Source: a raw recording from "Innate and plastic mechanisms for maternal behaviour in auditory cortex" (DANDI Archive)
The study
The authors image calcium in excitatory or inhibitory neurons of the auditory cortex of female mice while playing pure tones, recorded pup distress calls, or calls morphed to be faster or slower. They compare pup-naive virgins with females that have been co-housed with a mother and litter, to ask how much cortical sensitivity to pup calls is innate and how experience and oxytocin shape it.

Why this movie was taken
It is one of many recordings in the collection, not chosen for what it shows. It is the baseline of a pup-naive virgin female (C57BL/6) before co-housing; another session was taken after co-housing with slowed calls. In vivo two-photon imaging of a calcium indicator (type not stated) in excitatory neurons; a cell brightens as calcium rises with firing. Calls morphed in inter-syllable interval were played, but sound times are not stored, so no change can be tied to a given call. One grey panel, 232 frames about 0.26 s apart, 0 to 59.14 s, cut from raw frames 251-484 of 2020. Running mean of 3 frames (0.8 s), slight smoothing, fixed contrast, enlarged 1.5-fold; no motion or bleaching correction. Scale not recorded; the view may be rotated or mirrored.

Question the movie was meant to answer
Which excitatory cells, if any, change in brightness while morphed pup calls are played to a pup-naive female, and when?

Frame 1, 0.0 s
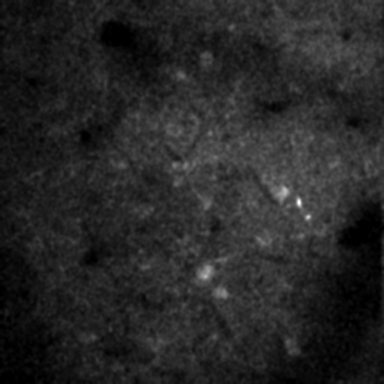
This is a thin optical section through the auditory cortex of a living pup-naive female, where excitatory neurons carry a calcium indicator amid a weave of dendrites and axons that gives the diffuse glow. When such a neuron spikes, voltage-gated channels admit calcium, the indicator brightens within a fraction of a second, and the signal decays more slowly as calcium is pumped out and unbinds. In other work, auditory cortical excitatory cells typically respond sparsely and variably to sound, held in check by local inhibition. Here the calls' rhythm is altered, probing whether this cortex responds to pup-call timing before maternal experience.

At the start, few neurons stand out: a bright soma with a dimmer neighbour close by, another soma beside two intense puncta, and a faint, tapering cell with a thin process, probably a pyramidal neuron and its dendrite. Most other cells barely rise above the neuropil, consistent with low firing, though weak expression would look the same. One frame cannot separate high resting calcium from heavy labelling, so this is only a reference. The compact puncta could be neurites crossing the plane or autofluorescent deposits; the dark gaps are probably blood vessels, which exclude indicator or shadow tissue beneath them.

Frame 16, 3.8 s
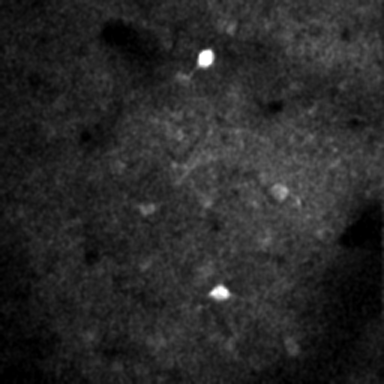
Two excitatory neurons fire strongly, while most of the population stays quiet. The dimmer cell of the lower pair brightens sharply between 0.5 and 1.3 s, sinks by about a quarter until 3.1 s, then climbs back to the same level by 3.8 s. This second rise needs fresh calcium entry, so the cell has probably fired in two bouts rather than simply holding its calcium up. Its initially brighter neighbour fades through the whole interval, as expected if calcium from earlier firing is being cleared.

The second neuron, near the upper vessel, begins as a faint ring, the usual look of indicator kept out of the nucleus. It starts to rise at about 2.3 s, then surges from 3.1 to 3.8 s, hiding the ring and revealing a thin process, probably a dendrite. This is probably a burst, and it overlaps the lower neuron's second rise; a call or spontaneous input could have driven either cell.

The two puncta wax and wane together, peaking near 1.3 and 3 s, making steady autofluorescence less likely, though the tissue moves slightly here and could flicker such thin structures. That movement may contribute to the faint pair newly visible at left-centre.

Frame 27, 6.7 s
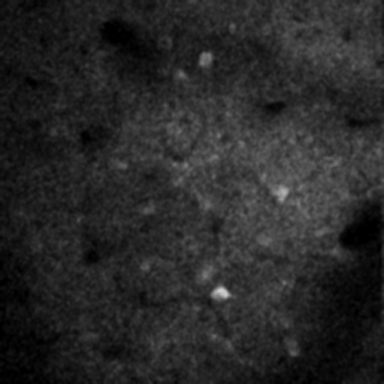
Both active neurons are now mainly clearing calcium, and no other cell fires strongly. The upper neuron falls steeply from 3.8 s to about 5.4 s, then more slowly, and by 6.7 s its dim centre is showing again. Such a smooth decline without a rebound fits a single burst, with pumps and exchangers removing calcium while the indicator unbinds it. Its thin process drops out by 4.4 s, before the soma dims much. Thin dendrites, with more membrane per volume, generally clear calcium faster, though a focus shift could also hide it.

The lower neuron peaks near 4.4 s and then declines steadily, dimming enough to reveal a darker patch, probably its nucleus. Its later decline suggests that its second bout outlasted the upper neuron's burst, although the brightest part of its soma is clipped at the peak. Its upper neighbour recovers slightly, peaking near 5.9 s, and a tapering cell beside the right-hand vessel begins to emerge at 6.7 s; both are modest rises, probably a few spikes.

The tissue shifts slightly around 4 s, which could explain the brief look of the left-centre pair, though a small calcium rise is also possible.

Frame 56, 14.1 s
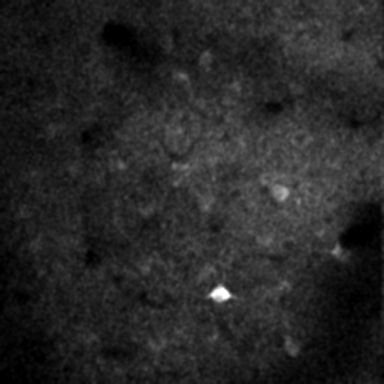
The lower neuron fires again in at least two separate bouts, while other excitatory cells join at different times. Its calcium falls until 7.7 s, surges to a peak at 9.0 s, declines through 13.3 s, and surges again by 14.1 s, when thin processes, probably proximal dendrites, light up on both sides of its soma. Such renewed rises need fresh calcium entry, probably from spike bursts; the roughly 5 s spacing could follow repeated calls or spontaneous input.

Just before the first bout, a small group brightens together at 7.7 s: an upper-right cell, a cell beside the central vessel with branching processes, and a spot next to the right-hand soma. They dim over the next second while the tissue hardly moves sideways, so this is probably a brief shared response. The lower neuron's upper neighbour follows, peaking with a curved neurite near 9.5 s. The tapering cell beside the right-hand vessel flashes near 6.9 and 9.8 s, then brightens at 12.8 s with a fine process and stays bright to 14.1 s.

The paired puncta flare near 7.4, 10.5 and 12.5 s while the adjacent soma stays nearly steady. This favours calcium in beaded neurites, perhaps another cell's axon, over autofluorescence.

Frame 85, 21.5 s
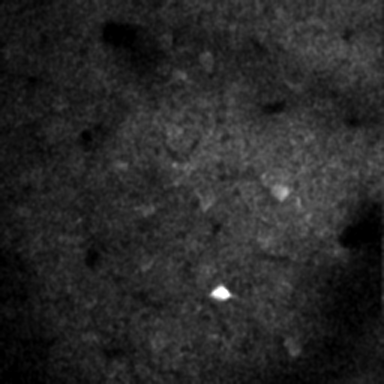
Activity passes briefly through several excitatory neurons, some staggered and some together, while the lower neuron is recruited repeatedly. A left-central cell, barely visible at 15.4 s, is bright at 16.6 s with a thin process, probably a dendrite. By 17.9 s the process is gone and the soma has mostly dimmed, so this was probably one short burst, quickly cleared. The lower neuron's upper neighbour peaks slightly earlier, near 16 s, but more weakly and with a slower fade. The vessel-side cell stays bright until about 16.5 s, so it was probably spiking repeatedly.

The upper-right cell peaks again at 18.4 s, together with the cell beside the central vessel and a ring-shaped cell left of the right-hand soma, and all fade by about 20 s. This is the same kind of joint event as at 7.7 s, so these cells probably share an input, although the tissue also shifts slightly sideways near 18 s.

The lower neuron's calcium dips at 16.1 and 18.4 s, with a small rise between, then climbs to a new high at 20.5 s, which needs fresh calcium entry. It is falling when its neighbour peaks, which weakens the idea that shared input always drives the pair together.

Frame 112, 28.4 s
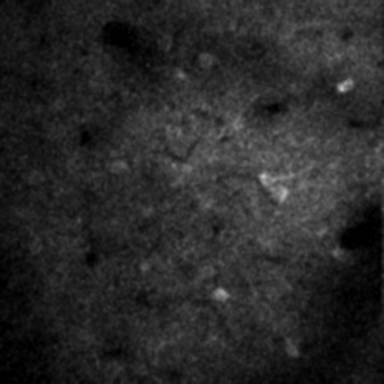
The lower neuron spends this interval clearing calcium, then a small group of cells brightens together at the end. The lower neuron's signal falls steeply from 21.5 to 23.8 s and then slowly, as expected when pumps and exchangers remove calcium after spiking subsides. It shows no clear new surge for about 8 s after its 20.5 s high, which weakens the idea of a regular 5 s drive.

The tapering cell beside the right-hand vessel begins to brighten near 21.5 s, peaks at 23.8 s with a thin process and fades by about 26.5 s, probably from several spikes. It flashes again at 27.6–28.0 s.

Between 27.6 and 28.4 s, the upper-right cell brightens abruptly. A bright spot and thin processes beside the right-hand soma light up with it, and the cell beside the central vessel is rising too. These sites also brightened together at 7.7 and 18.4 s, so the events recur about every 10 s. The tissue hardly moves sideways now, and structures brighten in this region with almost none fading. A change of depth would usually lose structures as well as reveal them, so a shared calcium response is the better reading. Regularly delivered sound or a slow internal rhythm could drive it.

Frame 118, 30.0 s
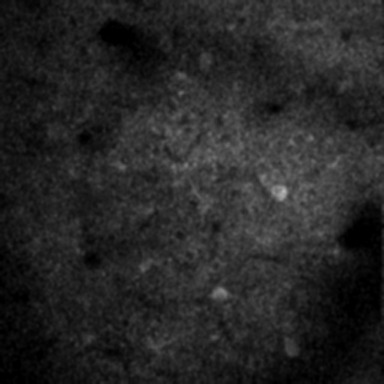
The group of excitatory neurons that brightened together is now clearing its calcium, and no cell gives a convincing new burst. The upper-right cell peaks at about 28.7 s and fades almost completely by 30.0 s, losing half its rise in about a second. The spot beside the right-hand soma and its thin process fade over nearly the same time, with a ring-like outline briefly showing at 28.9–29.2 s. The cell beside the central vessel peaks at about the same moment and declines slightly more slowly. Such a quick rise followed by a slower, smooth fall, shared by separate cells, fits a short burst of spikes cleared by pumps and exchangers.

The dark vessels nearby show no lasting change and the tissue hardly moves sideways, so a change of depth is the weaker explanation, though a very small one cannot be excluded. The right-hand soma keeps a steady brightness throughout, so it does not take part clearly.

The lower neuron stays moderately bright and goes on dimming slowly, with no sign of a fresh calcium surge. It therefore did not follow this event, although it began rising soon after the ones at 7.7 and 18.4 s.

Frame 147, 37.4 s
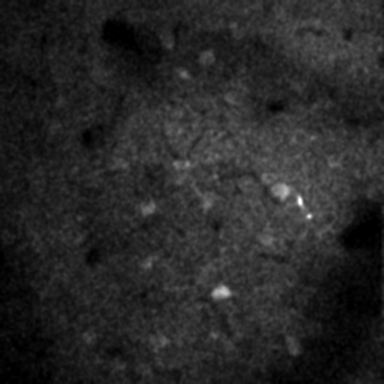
The lower neuron fires again after a long pause, while a cell beside the right-hand vessel gives a separate, brief response. The lower neuron's calcium sinks until 33.3 s, then surges to a peak at 34.8 s, lighting short processes on both sides of its soma. It falls by 35.4 s and rises again to 36.5 s before dimming, so it probably fired in two bouts; the side processes are brightest in the first. The roughly 14 s since its 20.5 s high further weakens a regular 5 s drive. The tapering vessel-side cell is bright with a fine process at 32.5 s and much dimmer by 33.8 s, another of its brief responses.

The paired puncta are nearly absent at 34.8 s but intense at 36.1 s, when a curved tail links them into a probable beaded neurite. The left-central cell brightens with them, peaks near 36.6 s and fades by 37.4 s, a time course much like its earlier burst. The puncta dim more slowly. The tissue makes a quick sideways shift, about a tenth of a soma width, at 36–37 s, so movement may have helped expose both, and may also add to the lower neuron's second rise. Calcium entry remains the likelier main cause in the left-central cell.

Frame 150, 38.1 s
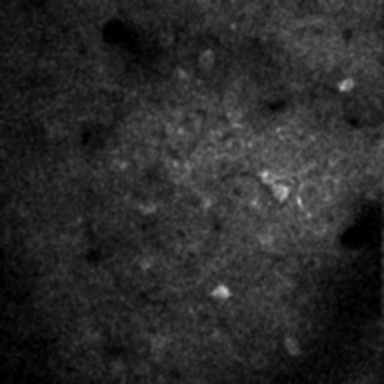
The same small group of excitatory neurons begins to brighten together again, about 10 s after its last event. Between 37.6 and 38.1 s the upper-right cell rises from almost nothing, and the spot beside the right-hand soma and the cell beside the central vessel rise with it. The events at 7.7, 18.4 and 28.4 s had the same members and nearly the same spacing. Shared input is therefore the best reading, since movement alone would hardly select the same few cells at such even intervals. Regularly repeated sounds could provide that input, but without sound times a slow internal rhythm, or movement by the mouse, remains possible.

The paired puncta and the left-central cell dim over the same half second, continuing a decline that began before 37.4 s. The tissue is also displaced slightly sideways here, which may alter the outlines of the right-hand soma and nearby vessels. The 28.4 s event came with hardly any such movement, so displacement is not needed to produce the response.

The lower neuron goes on dimming with no fresh surge, so it is not recruited at the start of this event.

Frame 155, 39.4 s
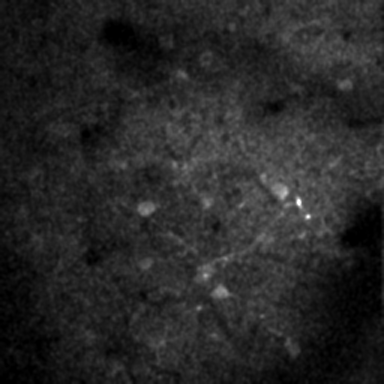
The group response peaks and fades, and the lower neuron's upper neighbour then begins to fire. The upper-right cell, the cell beside the central vessel and the spot next to the right-hand soma are all brightest near 38.4 s, then lose much of their signal by 39.4 s, as calcium is cleared. The paired puncta brighten next, peaking near 39.2 s, and the left-central cell is rising by 39.4 s. This order puts different excitatory neurons at different points after the same event, though it does not show that one drives another.

By 39.2–39.4 s the lower neuron's upper neighbour gains a bright spot, and a long, thin neurite extends from it toward the puncta, with fainter processes elsewhere around the pair. Its soma brightens steeply at the same time, so spikes travelling back into dendrites probably admit calcium along such a branch. A slightly different plane or tilt could help lay a long dendrite into view, and the tissue is still settling from a small sideways shift.

The lower neuron dims slightly and looks more triangular, with no new surge, so the pair again do not rise together.

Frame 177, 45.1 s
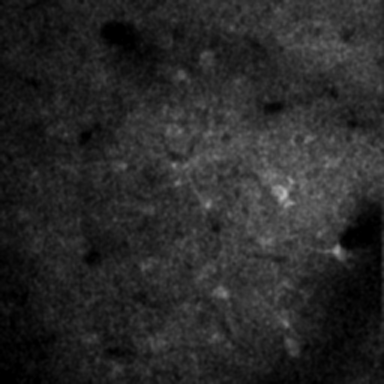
The upper neighbour of the lower neuron probably did fire near 39.4 s and is now clearing calcium, while the vessel-side cell responds twice. The neighbour's soma peaks near 39.7 s and falls over the next second; its long neurite is gone by 40.5 s, before the soma has finished fading. At 42.2 s the paired puncta and a small spot beside the lower neuron are bright again, yet the long neurite barely shows. This favours dendritic calcium, quickly cleared, over a plane that happened to contain the branch. The left-central cell fades after 39.5 s and stays dim when the puncta flare, so the two vary separately and the puncta probably belong to another cell.

The tapering vessel-side cell brightens with a fine process from 40.5 s, peaks near 41.5 s, fades by 43.8 s and is bright again at 45.1 s. The tissue scarcely moves sideways during the second rise, so brief spike bursts are likely both times. New processes around the right-hand soma begin to brighten with that second rise, so several neurites may be active together.

The lower neuron remains near its resting level without a new surge.

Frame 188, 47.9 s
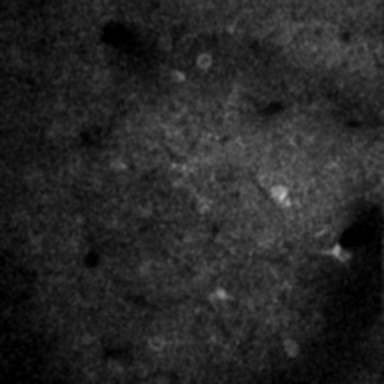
Several neurites near the right-hand soma become active in quick succession, while the vessel-side cell stays bright and the lower neuron remains quiet. Around the right-hand soma, two short processes peak at 45.6–46.1 s, when the diffuse neuropil glow is also high, and the paired puncta farther out peak at 46.6 s. The tissue hardly moves sideways at these times, so calcium entry is more likely than a shifting plane. The order is too slow for spikes travelling outward along one dendrite, which takes milliseconds, so these are probably separate neurites or inputs active at slightly different times. The right-hand soma itself brightens only slightly, perhaps from the overlapping processes.

The vessel-side cell peaks at 45.8 s and is still bright nearly 3 s after it rose, with its process visible. Several spikes, rather than a single brief one, would best explain such a slow decline.

The neuron near the upper vessel begins to sharpen into a ring by 47.9 s. The tissue starts a small sideways shift then, so a weak calcium rise and movement cannot yet be separated. The lower neuron dips slightly by 46.6 s and recovers by 47.4–47.9 s, a change too small to be called firing.

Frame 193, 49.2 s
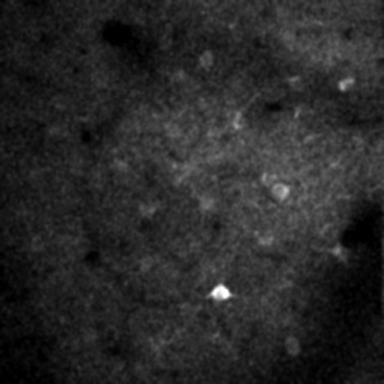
The lower neuron fires strongly again, just as the recurring group of cells brightens once more. The lower neuron's signal is modest until 48.4 s, then climbs steeply through 49.2 s, leaving a dimmer patch, probably the nucleus, and short processes lit on both sides. It is the steepest and largest change in the field, so spike-driven calcium entry explains it far better than the small sideways shift of the tissue near 48 s.

The upper-right cell and the cell beside the central vessel rise from about 48.4 s and are bright at 48.9–49.2 s, with the spot next to the right-hand soma and fine processes between them. This comes about 10 s after the 38.4 s event, as before. The lower neuron climbs alongside the group, as it did soon after the 7.7 and 18.4 s events, but it did not after those at 28.4 and 38.4 s. It may therefore receive related input on some occasions only.

The neuron near the upper vessel gives a small rise, by about half, near 48.5 s and is fading by 49.2 s; with the tissue shift just before, this is only possibly firing. The vessel-side cell dims, probably through calcium clearance.

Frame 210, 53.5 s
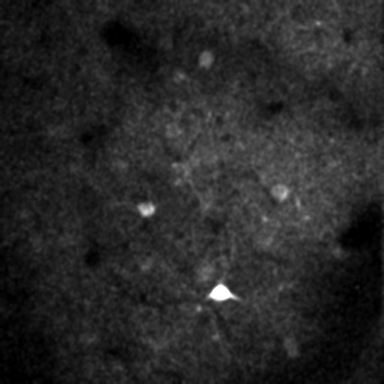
The lower neuron keeps its calcium high for over 4 s, so it is probably spiking repeatedly rather than clearing one burst. Its soma fills to the display limit by 49.9 s, hiding the dimmer nucleus and any further rise or fall. Its right-hand dendrite is longest and brightest at 53.3–53.5 s; since thin dendrites usually clear quickly, this suggests recent calcium entry, though a small depth change could also expose more of it.

Two other cells probably fire at different times. The left-central cell brightens at 50.7 s with a thin process, dims by 52.0 s and rises again by 53.5 s. The puncta reappear at 50.7 s too, but stay much fainter during the second rise, so the two probably belong to different cells. The upper neuron surges as a ring between 52.0 and 52.7 s, then fades, consistent with a smaller burst than at 3.8 s.

The upper-right cell, the cell beside the central vessel and the spot near the right-hand soma fade over about a second after 49.2 s, as after their earlier joint events, which fits calcium clearance. The tissue shifts sideways by about a tenth of a soma width from 50 to 52 s, so small changes in thin processes then are less reliable.

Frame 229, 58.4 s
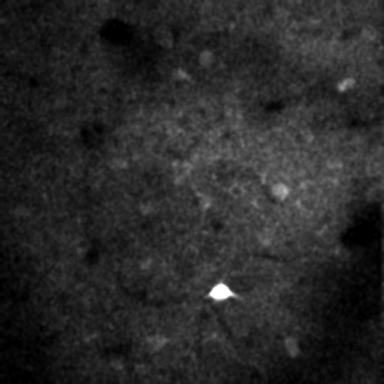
The lower neuron starts to clear calcium, then fires again, while the left-central cell completes a separate response. The lower neuron's bright area shrinks and its side dendrites nearly vanish by 56 s. By 56.8 s the soma has swelled back to the display limit, with dendrites on both sides and a faint process rising from its apex soon after. Such a return needs fresh calcium entry, probably from another burst, although some process visibility may reflect a small shift of the tissue near 57 s. Its bouts follow no even spacing.

The left-central cell peaks near 54.0 s with a thin process, then dims with a brief pause near 55 s and is almost gone by 57.6 s, as pumps and exchangers would clear a burst. The paired puncta are most intense near 57.4 s, when this cell is nearly dark, so the two fire independently and its response is probably real calcium.

The upper-right cell shows a small rise at 57.3 s, dips, then brightens by 58.4 s, about 10 s after its last event. It probably marks the start of the same group's next response. The puncta fade at about this time, as they do after their other flares.

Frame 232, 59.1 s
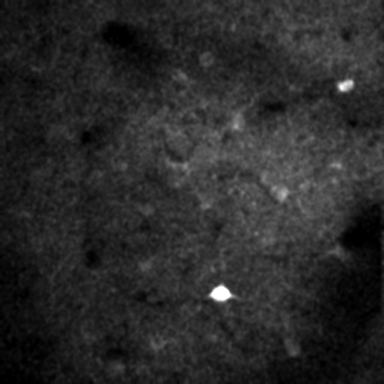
The recurring group of excitatory neurons brightens together for the sixth time, while the lower neuron stays highly active. The upper-right cell climbs to its strongest level at 58.9 s and then levels off. The cell beside the central vessel, with a branching process, rises with it from 58.6 s, and the ring-shaped cell left of the right-hand soma appears as it did at 18.4 s. The six events fall at about 7.7, 18.4, 28.4, 38.4, 48.9 and 58.9 s, a spacing near 10.2 s. Shared, regularly timed input, perhaps repeated sounds, is therefore likelier than a plane sliding between two depths, although small movements can still change the outlines of the right-hand soma and the upper neuron. The vessel-side cell brightens again by 58.9 s, which may be another of its irregular responses.

The lower neuron still holds high calcium at the display limit, while its apical process fades and its side dendrites shorten, probably because thin dendrites clear calcium first.

Across the minute, this neuron fires most strongly and repeatedly, and the upper-right group most regularly, with sparse, staggered responses in a few others. Without sound times, these could be call-evoked or spontaneous.

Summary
Excitatory neurons in this auditory cortex report spiking as calcium entering through voltage-gated channels; pumps and exchangers then clear it over seconds, usually faster in thin dendrites than in somata. Activity is sparse. The lower neuron dominates, with rises by 1.3 s and near 4, 9.0, 14.5, 20.5, 34.8, 36.5, 49.4 and 56.8 s. It is quieter from about 24 to 34 s and from 40 to 48 s, and is still bright at 59.1 s. Its side dendrites light up during strong bouts, and renewed rises after partial decay need fresh calcium entry.

A second pattern is regular. The upper-right cell, a cell beside the central vessel and nearby processes brighten together at about 7.7, 18.4, 28.4, 38.4, 48.9 and 58.9 s, every 10.2 s or so, and complete events fade within about 2 s. Other cells are irregular: a neuron near the upper vessel bursts at 3.8 s and more weakly near 52.7 s; the vessel-side cell brightens many times, longest at about 12.5–16.5 s and 45–49 s; the left-central cell responds near 16.6, 36.6, 50.7 and 54.0 s; and the lower neuron's upper neighbour near 9.5, 16 and 39.7 s. Small sideways shifts, near 18, 36–38, 48 and 50–52 s, make faint thin structures less certain then.

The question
The movie answers this partly. It shows that individual cells change, and when. The lower neuron is clearest: dim at 0.0 s, intense at 21.5 s, moderate at 38.1 s, low at 47.9 s and at the display limit at 59.1 s. The upper neuron's 3.8 s burst and the left-central cell's 16.6 and 54.0 s rises are convincing, and the vessel-side cell is likely. The upper-right cell, bright at 38.1 and 59.1 s, is the best candidate for a sound-locked response because it recurs so evenly. Without sound times, the movie cannot show whether any rise was call-evoked, or reveal tuning to call timing.

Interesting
1. The upper-right group repeats six times, each peak within 0.3 s of an even 10.2 s schedule. The same sites brighten each time, few structures fade, and the event at 28.4 s comes with almost no sideways movement, so a depth shift explains it poorly. A similar roughly 10 s recurrence appears in one or more cells in two other recordings from this mouse, one after co-housing, as expected if sounds were delivered at regular intervals. The recurrence is secure; its cause is not. Sound times, body tracking and a calcium-independent marker could separate a response from a movement or an internal rhythm.

2. The lower neuron and its upper neighbour often diverge: one falls at 16 s as the other peaks, and only the neighbour fires near 39.4 s. The lower neuron also starts to rise within about a second of the group events at 7.7, 18.4 and 48.9 s, but not those at 28.4 and 38.4 s. It may receive related input that succeeds only sometimes, or this may be chance. Many aligned trials, or paired recordings, would test it.

3. The lower neuron's bouts are irregular and reach its proximal dendrites, possibly reflecting bursting or unusually strong drive. Repetition is secure, but burst firing is only probable because brightness clips. Targeted electrical recording with and without calls, before and after co-housing, would test it.

